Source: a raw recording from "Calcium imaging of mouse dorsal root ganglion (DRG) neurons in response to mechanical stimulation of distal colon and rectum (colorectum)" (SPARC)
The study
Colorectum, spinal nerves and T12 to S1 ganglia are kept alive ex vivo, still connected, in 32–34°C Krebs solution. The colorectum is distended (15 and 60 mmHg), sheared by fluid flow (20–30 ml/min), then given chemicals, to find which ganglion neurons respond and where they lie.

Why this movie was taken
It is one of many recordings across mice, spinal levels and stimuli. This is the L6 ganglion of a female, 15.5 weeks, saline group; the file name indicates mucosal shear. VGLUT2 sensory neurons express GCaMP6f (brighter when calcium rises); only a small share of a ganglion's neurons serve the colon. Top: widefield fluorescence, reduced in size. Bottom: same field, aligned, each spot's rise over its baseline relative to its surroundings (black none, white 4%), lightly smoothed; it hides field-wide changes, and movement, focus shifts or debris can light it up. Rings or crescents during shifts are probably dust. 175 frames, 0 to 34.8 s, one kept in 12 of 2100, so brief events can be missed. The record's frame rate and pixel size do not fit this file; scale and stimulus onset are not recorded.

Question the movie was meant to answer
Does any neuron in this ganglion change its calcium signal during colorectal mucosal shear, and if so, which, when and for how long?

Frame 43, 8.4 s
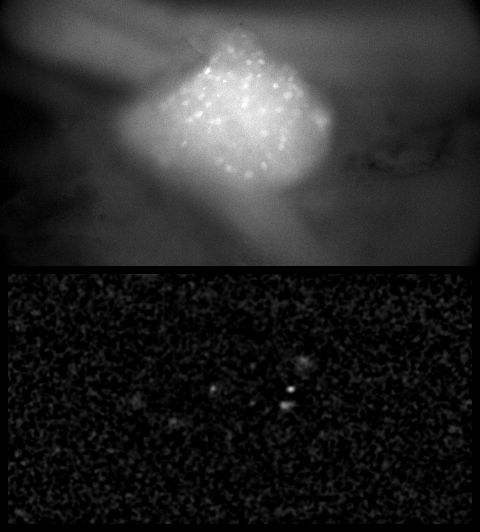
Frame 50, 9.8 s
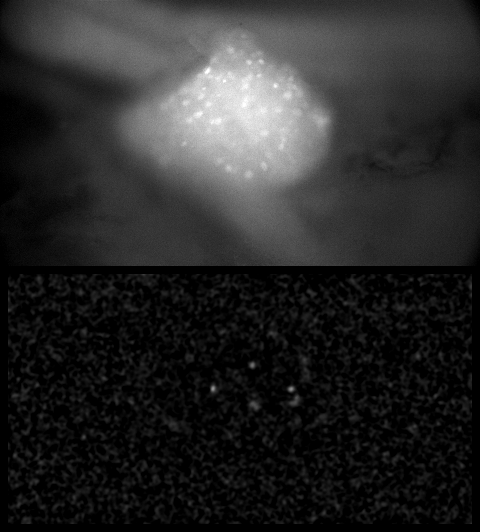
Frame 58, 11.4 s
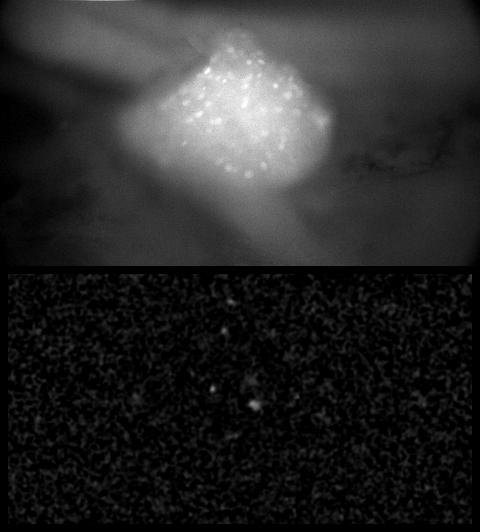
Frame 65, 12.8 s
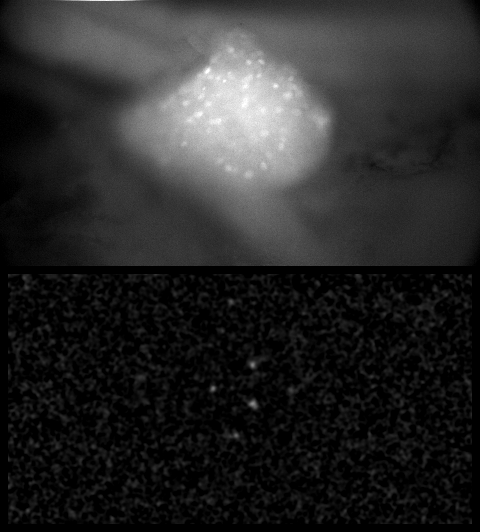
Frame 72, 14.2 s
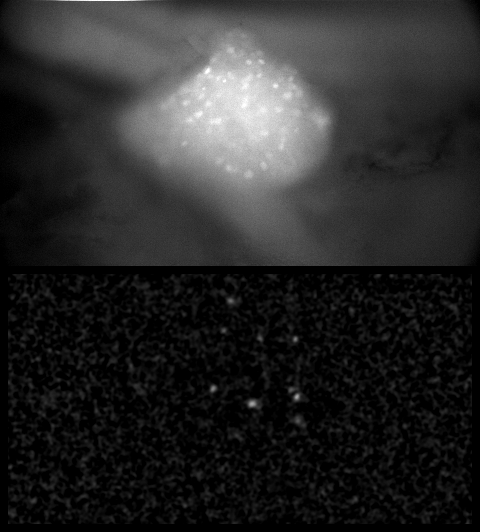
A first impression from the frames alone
Delayed repetitive firing nearly fills the probable flow period. Seen: the site is silent until about 6.6 s, roughly 2 s after the first step. It then pulses about every 1-2 s, often reloading before it clears, and stops within about 2 s of the second step. One further pulse comes at about 32.4 s. Inference: this is the best available match to a tonic, slowly recruited shear-sensitive afferent, perhaps driven by mediators released from the mucosa, which could explain the delay. Its site is also active in distension recordings, so spontaneous firing or sensitivity to several stimuli is equally open.

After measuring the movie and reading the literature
A ganglion cell that also fires without flow
One nerve cell in a mouse L6 ganglion gave about one calcium pulse every two seconds while fluid probably flowed through the colon, but it also pulsed before flow in 2 of 3 flow movies and before distension in 2 of 3, so the two-second delay seen here is not a reliable response.

The first reader saw a neuron near the middle of an L6 ganglion that is quiet, begins to pulse about two seconds after the tissue first shifts, keeps pulsing until just after it shifts back, and gives one late pulse. I asked whether this is real and whether flow drives it. The decisive controls, an unstimulated recording, logged flow onsets and blocked flow, were not available.

The activity is real. The site at x=252, y=136 shows fifteen calcium peaks with a median interval of 1.7 s: none in the 4.5 s before the first step, twelve in the 22 s between steps, three after. Rebuilding the trace from the fluorescence panel with my own alignment gives the same curve (r=0.97). The cell disc varies by 7.1% and the ring around it by 1.2%, and nothing jumps at the step, so neither movement nor the display processing makes it. The exact number of pulses is less secure, because it falls when a stricter threshold is used on the noisier trace.

The cause is much less clear. The ganglion shifts for 22 s in all three shear movies, so reading that window as flow is a sound inference. The same spot is active in all five other movies I opened, its centre constant to within about 0.7 pixel. It pulses before the step in two of three shear movies, four times in 16.8 s, and before the first movement in two of three distension movies. It therefore fires without flow, which largely meets the reader's own refutation condition. The silent two-second delay appears in one of three shear movies; in the third, a pulse follows the step by 0.4 s. With intervals of about 1.7 s, such a wait needs no mediator, and none was tested.

A modest effect of flow remains possible. Activity is highest in the window in all three shear movies, and the two not used to choose the cell give p=0.011 for level, but their pulse rate gives p=0.139. The main movie's window alone gives p=0.20. The cell was one of about 73 active sites, and as many go down with flow as go up. Its late bouts in all three distension movies are not specific either: 28 of 110 sites are as extreme in one direction or the other at the 1% level.

The nearest paper I opened, the source (PMC7991386), reports shear-evoked spikes usually below 2 Hz with transients of about 1.3 s and defines muscular-mucosal afferents. A slowly pulsing L6 cell would be ordinary there, and an earlier paper from the same laboratory is similar. Nothing secure is left as new. My estimate for this one cell: ongoing intermittent firing, with chance overlap or mild modulation, about 63%; a weakly flow-sensitive neuron, about 30%.

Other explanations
1. A weakly shear-sensitive neuron with ongoing firing, possibly muscular-mucosal: about 30%. For: higher in the window in 3 of 3 shear movies; held-out level test p=0.011. Against: lyr3_3 barely changes (0.39 to 0.50 pulses/s); 4 pulses precede the steps; held-out rate test p=0.139. Its distension bouts at about 25-31 s in 3 of 3 movies (joint p=0.0045) are not specific: 11 of 110 active sites reach p<0.01 the same way and 17 of 110 the opposite way, and this cell ranks eighth. I chose that window after seeing the traces, so I no longer count it in favour.

2. Slow recruitment by mucosal mediators (the reader's idea): about 3%, counted inside rival 1. For: a 2 s wait in 1 of 3 shear movies. In lyr2_3 the first pulse after the step also comes 2.5 s later, but another came 0.7 s before it. Against: in lyr3_3 a pulse comes 0.4 s after the step, and the lag scan finds no shared lag. At about 0.5 pulses per second a 2 s wait is one ordinary interval. Mechanism untested: no mediator was measured or blocked.

3. Movement, focus, dust or display processing: about 2%. Against: no jump at the step; compact spot after independent alignment; the disc, not the ring, changes.

4. Two overlapping cells blended, or wrong-cell matching across focal layers: about 5%. For: a dimmer neighbour about 5 px away has partly different timing, and the layers may differ in depth. Against: constant pulse centroid.

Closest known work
Nearest: PMC7991386 (opened): same preparation, indicator and stimulus; shear spikes usually below 2 Hz, resolved singly. Same: slow repeated transients during shear. Different: 12 male mice, and no delay or pre-flow firing found in what I read. Left as new: nothing secure, only a 2 s delay in 1 of 3 shear movies.
PMC6513768 (opened, passages only): same laboratory; 791 lumbosacral colorectal neurons, 90.8% in L6; of L6 afferents 29% mucosal and 18.4% muscular-mucosal; 27 s recordings; few spikes at threshold stimuli. Same: L6 responses to shear imaged in single somata. Different: sorted by class; the passages found show no recruitment delay and no ongoing-firing control.
PMC6288476, PMC3791392, PMC10105732, PMC11144134 (not opened, titles and abstract openings only): colorectal afferent review, stretch-evoked firing of endings, Piezo2 in mucosa and afferents, endings near enterochromaffin cells. Leads only.

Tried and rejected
- A movement artefact: rejected by the step test, re-aligned traces and disc-against-ring test.
- Sampling and processing: one frame in 12 leaves 0.2 s spacing, enough for transients of about 1.3 s but able to merge close spikes, so 0.55/s is a rate of calcium peaks, not spikes. The bottom panel's smoothing and local background cannot create the bout, since the top panel alone shows it, but widefield blur could add light from the neighbour.
- My first lyr3_3 reading was off by about 2 px because the bottom panel appears to be aligned to frame 1; corrected in a check, same conclusion.
- Lag scan from -4 to +4 s: main movie best at 2-3 s, lyr2_3 flat from 0 to 2 s, lyr3_3 best at or before 0 s.
- Distension-locking: dropped after the all-site test.
- Site ranking for shear: second of 73 (joint p=0.005; first is x=259, y=71 at p=0.0004); both tails equally populated.
- A check failed with a syntax error and gave no result.
- Not run: other animals or levels (all five slots went to this ganglion), unstimulated recordings, flow block, nerve cut.

